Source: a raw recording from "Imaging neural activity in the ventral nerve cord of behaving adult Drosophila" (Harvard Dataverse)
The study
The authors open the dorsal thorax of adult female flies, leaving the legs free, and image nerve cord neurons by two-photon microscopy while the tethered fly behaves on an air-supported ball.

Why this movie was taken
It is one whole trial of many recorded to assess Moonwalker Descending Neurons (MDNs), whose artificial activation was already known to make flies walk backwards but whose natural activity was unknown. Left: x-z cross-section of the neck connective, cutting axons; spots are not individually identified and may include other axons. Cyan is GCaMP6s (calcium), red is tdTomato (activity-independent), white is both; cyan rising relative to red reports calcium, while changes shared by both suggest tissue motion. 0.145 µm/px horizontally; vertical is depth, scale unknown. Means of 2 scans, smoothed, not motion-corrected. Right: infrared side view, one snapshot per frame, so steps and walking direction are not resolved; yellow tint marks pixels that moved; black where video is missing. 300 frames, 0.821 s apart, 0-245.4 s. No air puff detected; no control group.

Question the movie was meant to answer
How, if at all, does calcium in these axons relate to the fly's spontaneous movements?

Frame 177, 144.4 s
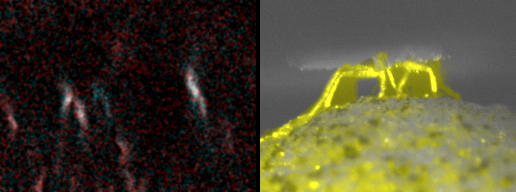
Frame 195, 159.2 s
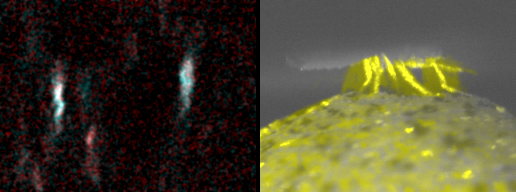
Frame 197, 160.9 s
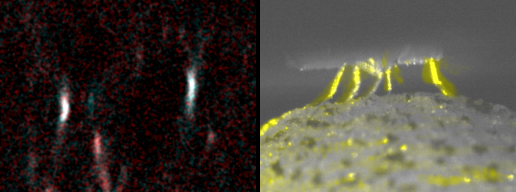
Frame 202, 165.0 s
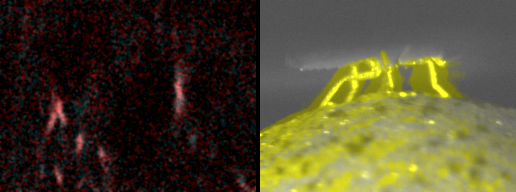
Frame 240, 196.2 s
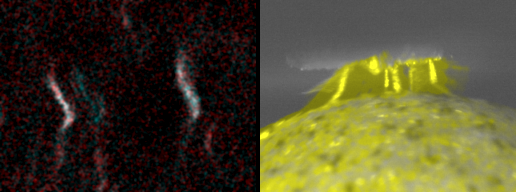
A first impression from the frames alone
Calcium during sustained walking-like movement looks lower than at rest, suggesting suppression below a resting level. Seen: both axons are strongly tdTomato-weighted around 174.8 and 182.2 s, while legs and ball move extensively and the ball is streaked at 182.2 s. They look similarly low at 62.4, 227.3 and 245.4 s. Just after the early standstill, at 14.0 s, they are pinkish-white, a less extreme state. Inference: the axons may have some tonic activity at rest and be actively silenced in one locomotor mode, perhaps fast forward walking, so the meaningful signal would go both ways. Bleaching or drift is a rival explanation, but the low at 62.4 s comes before the strong bursts at 69-110 s, so a steady loss alone does not account for it.

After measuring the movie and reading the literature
Backward-walking neurons: lower calcium in walking than standing?
In this film the low calcium of backward-walking command axons during long movement is real, but the "rest" it was compared with was a three-frame decaying tail; in 1 of 3 flies, calcium stayed higher through long quiet standing than during walking, and active silencing was not tested.

What could not be tested comes first. The claim needs forward walking separated from other movement, a stable rest level, and a sign of inhibition. Direction is unresolved, this film has only 11 still-ball frames, and calcium cannot show inhibition. The one general test possible here, still versus moving, failed (p=0.39).

The low itself is real. Over frames 209-225 the green/red ratio averages 0.28 and 0.30 in the two axons. The axons agree (r=0.97), an unmasked measurement gives the same low, and an equal low at frames 76-83 recovers, against bleaching.

The resting level is not established. In frames 13-17 the ball is still, the front legs move in the first two frames, and the ratio falls throughout from 0.94 to 0.50, as fast as falls during movement. The film's other full standstill rises from 0.57 to 1.37.

Still-ball frames mix behaviours. In main, 1454 and fly 3, 12 of 12 episodes with moving legs, seen mostly as front-leg movement resembling grooming, end lower than they began. In fly 3, three of four longer rests end near its walking low, so walking there is not below the lowest non-walking level. Against this, main's lowest still value, 0.50, stays above its walking low, and other rests ended high.

One of three flies supports part of the idea. In 170502 fly 1 the ratio is 1.50 still and 0.65 moving (p=0.004, the test's minimum). Five of five standing bouts exceed adjacent walking, and stay flat or fall with half-times of 14-45 s, which suggests maintained calcium. Against: 12 of 181 moving frames are as high, the bout level varies fourfold, axon depth shifts in standing, and full standstills elsewhere rise in only 1 of 2 per film.

Could processing make this? Two-scan averaging doubles moving axons, but affects both colours. Clipping hides peaks. Saturation, depth and focus cannot easily explain a twofold ratio change while spot b stays at 0.96, but b is unidentified.

The nearest paper is the source, PMC6197219: MDN events before backward walking, with no rest versus forward-walking comparison in the passages read. Larval MDNs are already known to be preferentially active in backward rather than forward crawling. What is left as new is one fly's elevated calcium in quiet standing.

Verdict: an ordinary low outside activity bouts, silencing untested, and a one-fly lead. The decisive check is ball velocity with standing, grooming, forward and backward epochs separated in all MDN flies.

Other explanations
(1) MDN calcium is held up in quiet standing and is lower in walking, about 28% as cause here. For, 1 of 3 flies (170502 fly 1): 5 of 5 bouts of 7-32 s exceed adjacent walking in both axons (the first bout has only a later neighbour); after their first 4 frames they are flat or fall with half-times of 14-45 s, far slower than falls during movement in main; only 4 of 109 still frames are at or below the moving median. Spot b is 0.96 still and 0.96 moving. Against: 12 of 181 moving frames reach the still median; bout level varies, axon a 0.59-2.33; full standstills rise in only 1 of 2 in each of main, 1454 and fly 3, mostly one frame long.

(2) Active inhibition below a resting set point, about 7%. For: compatible with (1). Against: no measurement separates it from absent drive, and in fly 3 leg movement on a still ball reaches the walking low.

(3) Bleaching, drift or focus, about 5%. For: main slope -1.27 log2; ratio-depth correlation -0.42 in main and 0.63 in 170502 fly 1, where axon R lies 6-10 px deeper in four of five standing bouts than in neighbouring movement. Against: the early low recovers; fast ratio changes do not follow tdTomato; spot b is flat. Spot b is unidentified and not known to be calcium-responsive.

(4) Clipping of bright pixels, up to 246 px in a window, understates peaks, not lows.

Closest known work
PMC6197219 (opened, passages): nearest; same data, MDN events precede backward walking. Left as new: the level in quiet standing versus movement, here in 1 of 3 flies.
PMC6097840 (opened, passages): larval MDNs preferentially active in backward, not forward, crawling (CaMPARI), and arrest forward crawling via Pair1. Same: low in forward. Differs: larva, no quiet-rest level in the passages read.
PMC7710706 (opened, passages): MDN activation shifts resting or forward-walking state to backward; images downstream cells, not native MDN activity, in the passages read.
PMC9605690 (opened, passages): a very small fraction of descending neurons encode rest; authors speculate that they suppress other behaviours or hold posture. MDN not named as one in the passages read.
PMC11446846 (opened, passages): halting neurons co-activated with MDN; no native MDN recording in the passages read.
PMC13001486 (opened, passages): synchronous adult MDN voltage responses and resting potential; no walking versus rest in the passages read.
PMC8298091 (not opened).

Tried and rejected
Ball-streak anisotropy as a speed measure: no useful relation (rho 0.09 main, 0.00, 0.15, -0.18), but without a positive control it says nothing about speed. Walking direction could not be recovered. The cyan-only spot as a control was dropped: it covaries with the neighbouring axon. Treating all still-ball frames as rest was dropped after front-leg movement was seen in most of them outside 170502 fly 1. "Quiet standing raises MDN calcium in every fly" was tried and failed: 1 of 2 full standstills rise in each of main, 1454 and fly 3.

